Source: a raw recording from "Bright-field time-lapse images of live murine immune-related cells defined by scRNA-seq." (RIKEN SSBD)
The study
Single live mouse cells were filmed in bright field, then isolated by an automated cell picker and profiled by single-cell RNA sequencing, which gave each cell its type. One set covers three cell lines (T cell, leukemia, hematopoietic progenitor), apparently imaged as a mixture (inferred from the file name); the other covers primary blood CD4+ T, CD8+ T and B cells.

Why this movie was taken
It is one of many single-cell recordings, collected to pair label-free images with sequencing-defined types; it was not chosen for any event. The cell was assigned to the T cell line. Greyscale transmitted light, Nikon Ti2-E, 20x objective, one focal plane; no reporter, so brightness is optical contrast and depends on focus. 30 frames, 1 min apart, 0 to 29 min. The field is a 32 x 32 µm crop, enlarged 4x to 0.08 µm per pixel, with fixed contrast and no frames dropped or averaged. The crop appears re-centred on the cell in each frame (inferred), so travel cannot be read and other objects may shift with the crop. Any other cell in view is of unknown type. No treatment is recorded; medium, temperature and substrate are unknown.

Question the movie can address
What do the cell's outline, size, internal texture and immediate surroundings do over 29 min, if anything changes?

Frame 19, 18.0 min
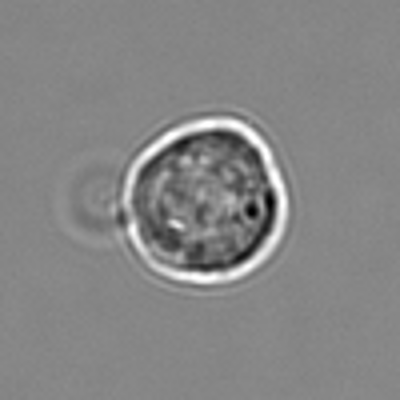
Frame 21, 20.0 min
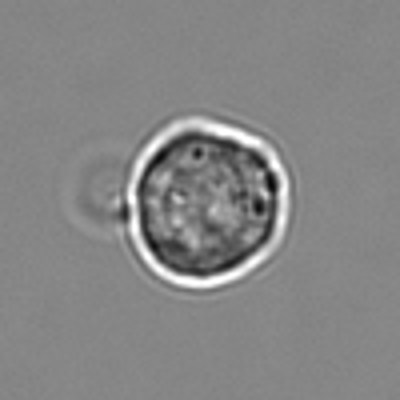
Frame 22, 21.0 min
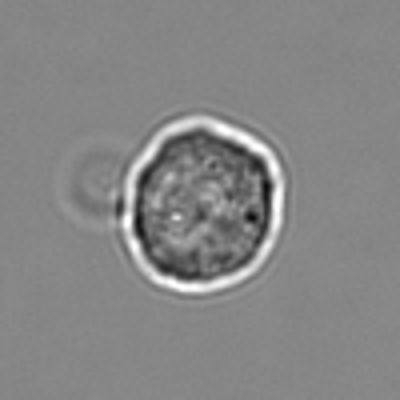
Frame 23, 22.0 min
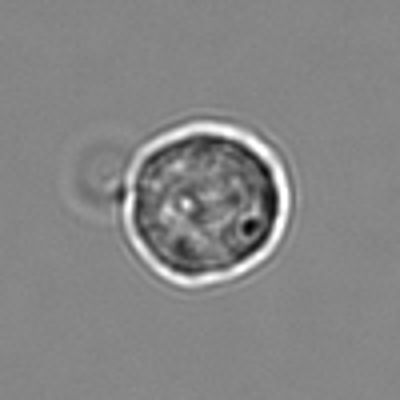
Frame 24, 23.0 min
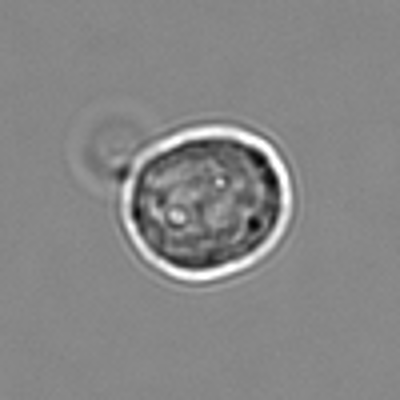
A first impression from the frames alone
Possible slow whole-cell turn or cytoplasmic swirl, reversing an earlier opposite turn. The notes rejected rotation from single-minute steps, but the net displacements agree. From 17 min the ringed body swings clockwise by roughly 40° by 24 min. The prominent dark spot swings about 30° by 24 min, and the bright granule several tens of degrees by 20 min. The small granule moves along the margin from one side of the peak site to the other by 27 min. Earlier (0-8 min) the body and the far-flank dark spots drifted the opposite way by tens of degrees, with a pause between. Angles are judged by eye, and granule identity is uncertain because of contrast changes. The unequal angles favour a turn plus internal or cortical flow over a rigid rotation. The body reverses after 24 min while the dark spot does not, so the coupling would be temporary. This revises the notes' claim that the body moves independently of the cell. A slow reversing turn in an unpolarised lymphoid cell could reflect cortical flow, a weakly adherent pivot or fluid drift.

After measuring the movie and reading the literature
A loose T cell slowly turns back and forth
In one mouse T cell, an attached particle and a granule on the opposite side swung together by about 40 degrees in 7 min, after an earlier opposite swing of the particle, most simply a slow turn of a loosely held cell for which thermal jostling would be enough, although the cause was not tested.

The first reader suspected a slow turn that reverses. In this one cell the landmarks support it, more firmly than the interior does. A small ringed body touches the left of the cell. Its contact spot, found automatically, moves 63 degrees anticlockwise in the first 8 min, pauses, then moves 44 degrees clockwise from 17 to 24 min. A dark spot on the opposite flank moves 40 degrees in that second window, and the line joining them swings 42 degrees at nearly constant length. This does not depend on locating the cell centre.

The test that came out against it: interior texture should follow the later turn without help from the dark spot. With the spot masked it does not (sum +5 degrees, one -24 step). For the early turn texture does follow the body (7 of 8 two-minute shifts agree in sign), and over the whole movie the correlation is 0.36-0.62, above shifted controls. Finer subsets are mixed, and disc registration was too noisy to settle it. A whole-cell turn therefore stays the best reading at about 0.7; a turn of the periphery alone is not excluded.

Details differ from the first account. Body and spot turn nearly equally from 17 to 24 min, though not if counted from 16 min (40 against 22). The bright granule drifts to the cell centre and is no angular marker. After 24 min body and spot part by 25 degrees.

The cause is untested. A free sphere this size should turn about 17-20 degrees per minute thermally; the body's steps are less than half that, uncorrelated, with rotational diffusion 4-6 times below free. Hindered thermal turning is enough, under assumed temperature and viscosity. The runs are long for a random walk (p 0.044 to 0.004 by noise assumption), but were picked afterwards.

Could processing have made it? No frames are duplicated, and enlargement or re-centring shifts but does not rotate contents, so cropping cannot swing the chord. Cropping does hide drift and neighbours, and one focal plane hides tumbling.

It repeats in 1 of 5 other movies: in another T cell two of three granules turn 76 and 78 degrees, the third 39. The other four were unclear, untestable or not comparable. No wider claim about T cells is made. The record mentions no rotation and no source paper was found. The nearest opened paper tracks granules in shear-rolled HL-60 cells; only reversing turning without recorded imposed flow is left as new. Practical lesson (inference): frame-to-frame texture change in such movies can include turning.

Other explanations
1. Peripheral or cortical turn, or swirl, with the core not following: about 0.15. For: masked texture fails in F18-25; texture gain 0.5-0.75, lower inside in some windows. Against: early texture follows the body; a simulated rigid turn also gives gain 0.75, or 0-0.75 with static texture, so the gain is not diagnostic.
2. Active turning by shape change against a pivot, as driver: about 0.15. For: the outline deforms continually. Against: it does not turn with the body, and thermal torque suffices.
3. Fluid drift as driver: about 0.2. Untestable in the re-centred crop.
4. Body sliding or swinging on its own: about 0.1 for the main turns, but likely after F25, when body and spot part by 25 deg. Against for F18-25: constant chord.
5. Centroid error or changing granule identity: about 0.05 for the main turn, given the chord; real for the bright granule and partly for the small one.
6. Some out-of-plane tumbling: likely minor; granules change radius.

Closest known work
PMC5349612 (opened, passages), the nearest: intracellular granules in HL-60 leukaemia cells used to track rotation of rolling cells. Same: label-free rotation from granules in a round blood-lineage cell. Differs: shear-driven rolling on P-selectin, dark field, seconds. Left as new: reversing in-plane turning of resting T-line cells without recorded imposed flow, in 2 of 4 T cells looked at.
PMC12387757 (opened, passages): nucleus and cytoplasm rotate clockwise in isolated spread Caco-2 cells, actomyosin-driven. Differs: adherent, internal, one-handed, hours.
PMC3236752 (opened, passages): suspended HeLa cells rotated magnetically; imposed torque.
PMC5899089 (opened, passages): free-floating yeast turned by optical tweezers; imposed.
Nothing closer in checks (title and abstract searches only).

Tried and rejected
Threshold segmentation failed at frame 3; replaced by a closed-path halo fit, checked by overlay. Centroid-free disc registration was noisy: F18-25 inner -32, mid +14, annulus +38 against body +44; F1-9 inner -74, mid +24, annulus -16 against -63; not used as proof. Aligning texture by the body angle beats no rotation only at 4 min (p = 0.04), not at 1-3 min, over the whole interior. Chained texture angles break at F22-23 (-45) and are not used for the main cell. Inner-slower shear was rejected as undiagnostic. Masking the dark spot removed the later-window texture agreement, so that support was withdrawn.

